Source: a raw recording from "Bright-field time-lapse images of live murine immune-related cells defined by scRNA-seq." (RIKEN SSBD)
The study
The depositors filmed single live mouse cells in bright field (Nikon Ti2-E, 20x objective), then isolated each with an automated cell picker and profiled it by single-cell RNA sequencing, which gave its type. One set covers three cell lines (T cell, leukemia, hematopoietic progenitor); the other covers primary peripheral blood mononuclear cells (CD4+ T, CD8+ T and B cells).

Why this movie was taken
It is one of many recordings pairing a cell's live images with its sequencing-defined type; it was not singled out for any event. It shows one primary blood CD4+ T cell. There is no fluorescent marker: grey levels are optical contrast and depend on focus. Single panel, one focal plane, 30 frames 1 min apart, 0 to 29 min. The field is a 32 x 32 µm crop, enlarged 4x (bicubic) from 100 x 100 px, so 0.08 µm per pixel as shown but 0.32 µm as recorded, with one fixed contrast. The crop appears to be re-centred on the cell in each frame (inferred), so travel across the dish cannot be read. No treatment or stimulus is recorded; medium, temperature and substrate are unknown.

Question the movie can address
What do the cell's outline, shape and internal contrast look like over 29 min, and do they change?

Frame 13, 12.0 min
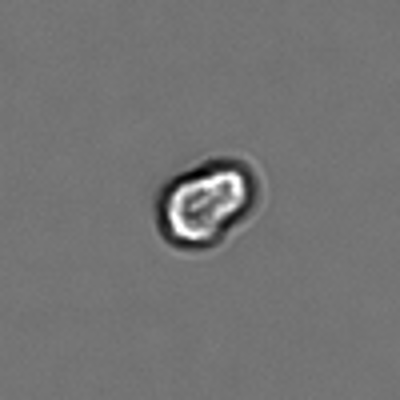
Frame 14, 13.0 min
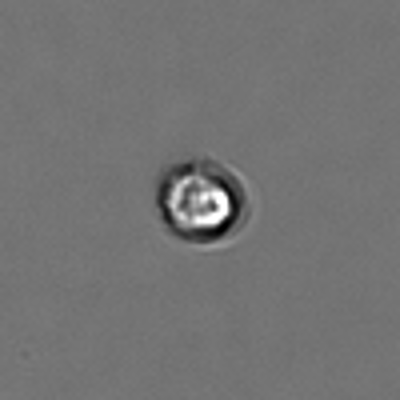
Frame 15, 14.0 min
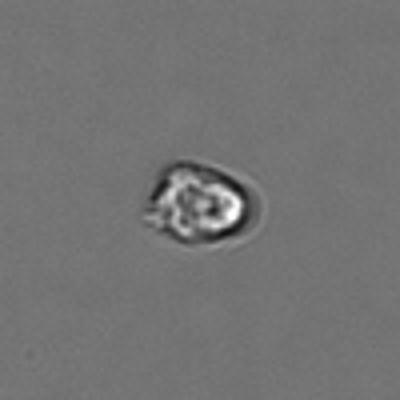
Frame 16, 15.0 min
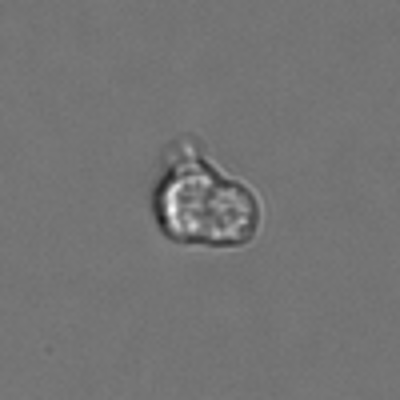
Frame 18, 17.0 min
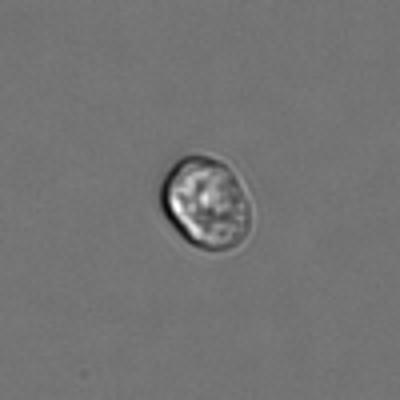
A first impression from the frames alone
The protrusion site may point to where the cell goes next, even when the direction of travel changes. The summary finds no fixed relation between travel and body axis, but protrusion site is a different variable. Reading the contact sheets by eye, the foot at 10 min faces roughly the side toward which the cell then makes its 10 and 12 µm steps. The tuft at 14 min and veil at 15 min lie on another side. The speck then shows the cell shifting slowly toward that side until about 17 to 18 min, including a small turn toward the veil. The wisp at 21 min and ragged margin at 22 min again lie broadly on the side toward which the cell moves from 21 to 23 min. If protrusions come before turns, passive drift alone would not readily explain it, so this is a route to separating crawling from carriage in a movie without an absolute reference. The inference is weak: there are only about three changes of direction, protrusions were picked by eye, and re-centring on an asymmetric outline can itself create apparent shifts of around 1 µm.

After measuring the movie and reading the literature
T-cell protrusions do not forecast its path here
In a half-hour film of one mouse CD4+ T cell, five hand-picked bulges point roughly the way the cell next moved. They match its previous move as well, and over all eleven visible bulges the cell turned toward the bulge in only 5 of 10 testable cases, so the bulges do not forecast its path.

The question is whether the bulges this blood T cell puts out tell where it goes next. The test the claim most needs, turning toward the side of the protrusion, came out at chance: 5 of 10 testable events by hand, 10 of 19 by automated score, and 2 of 4 among the reader's own. Subtracting neighbouring cells, which would show what is drift, cannot be done in these crops.

The travel itself is real. The background registers in 29 of 29 frame pairs and the speck follows it in 12 of 12 frames. Speck and texture are one reference, and whether it is dish or camera was not settled. The cell goes 84 um, mostly down the image: two steps of 9.9 and 12.6 um, a slow sideways stage from 13 to 18 min, and a second run to 22 min. The excerpting (re-centred crops) did not create this, since background-only and centroid-corrected steps agree, but it can bend the smallest steps.

The five named protrusions point within 65 degrees of the next step (cosine 0.76). They match the previous step too, 5 of 5 (0.70), so they do not lead. With all eleven visible protrusions the cosine is 0.30 or 0.19; the first has a permutation p of 0.021, which favours the reader, but the previous step gives the same, and nothing is left after mean drift is removed. My angles were not blind and the automated masks err in this cell. The score is not insensitive: in one deforming CD8+ cell it finds alignment, but more with the previous step (21 of 25) than the next (16 of 25). A CD4+ cell, plate7_86, gives a positive drift-subtracted value on 6 events.

Cause is inference. All six cells head into one quadrant (p=0.002), and 58 of 59 steps over 5 um point down the image, many made by round cells. That suggests a shared passive component. Against it, this cell makes 7 of 7 fast steps while elongated and its three round frames are slow, and headings differ between plates. Active movement with a front other than the visible bulge is therefore open.

What survives is two events, the tuft at 14 min and veil at 15, before small steps off the drift axis. Nearest in print, HL-60 cells grow pseudopods when turning, and pseudopod-set direction is known in other amoeboid cells. The record says nothing on this. For this one cell, protrusions align loosely with a persistent path and do not forecast its turns; nothing new is shown.

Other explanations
1. Protrusions lead turns throughout (about 5%). For: five named events 5 of 5 within 90 deg; all-eleven raw permutation p=0.021. Against: turn toward protrusion 5 of 10; previous step matches equally.
2. Brief protrusion-led crawling only in the slow stage, 13-17 min (about 10%). For: tuft (error 6-7 deg) and veil (33-42 deg) precede steps of 1.6-2.5 um off the drift axis, and the turn at the veil goes to its side. Against: 2 events; the tuft already matches the previous displacement (5-24 deg, though that was only 0.3 um); passive swing of a held cell would do the same.
3. Active crawling whose front is not the visible bulge (about 25% as the main source of travel). For: fast steps only when elongated (7 of 7). Against: common heading in 6 of 6 cells, round cells equally fast. Compatible with (a).
4. Re-centring or outline artefact. Not the cause of the travel: background-only and centroid-corrected steps agree. It can alter angles of steps under about 1 um, and changes some test values (0.30 against 0.19).
5. Stage motion or camera-fixed pattern: cross-movie pattern match inconclusive; not excluded.
6. Trailing protrusions: opening-residual score negative at lags -1 and 0 after drift removal (down to -0.48, one-sided p for alignment up to 1.00), but its mask is unreliable and the bump score does not reproduce it.

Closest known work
Nearest: PMC5614560 (passages opened), HL-60 neutrophil-like cells in collagen: pseudopods grow in number and size when cells turn, and Arp2/3 inhibition lowers turning. Same: protrusions tied to direction change. Differs: 3D, fluorescent, automated scoring, different cell.
PMC3212573 (passages opened), Dictyostelium: walking, gliding or swimming with one pseudopod cycle; free swimmers go about 3 um/min toward the extended pseudopod. Same: weakly held cells. Differs: organism, 20 s sampling of swimmers, and speed below the 10-17 um/min steps here.
PMC7877599 (passages opened), Dictyostelium, neutrophils, stem cells: pseudopod position and polarity give directional memory. Same: direction follows pseudopods. Differs: individual pseudopods scored, which 1 min frames cannot resolve.
PMC12148041 (abstract only, not opened): swimming fat body cells.
Left as new after these: nothing demonstrated.

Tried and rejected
Could not be run: neighbour or debris drift subtraction (crops only), blind hand scoring (displacements already seen), sub-minute timing.
Opening-residual score, three radii and three displacement definitions: nil or negative in the main movie, mask faulty; positive in CD8+ plate3_36 at lag 0 (0.25-0.54 raw). Pale-side score: raw positives at lags +1 and +2 (p 0.023, 0.008) gone after drift removal. Bump score: stray raw positives in the main movie at lag +2 (p 0.02-0.03), not at lag 0 or +1. Many lags were searched without correction. Cross-movie pattern match: inconclusive. One script failed on syntax.

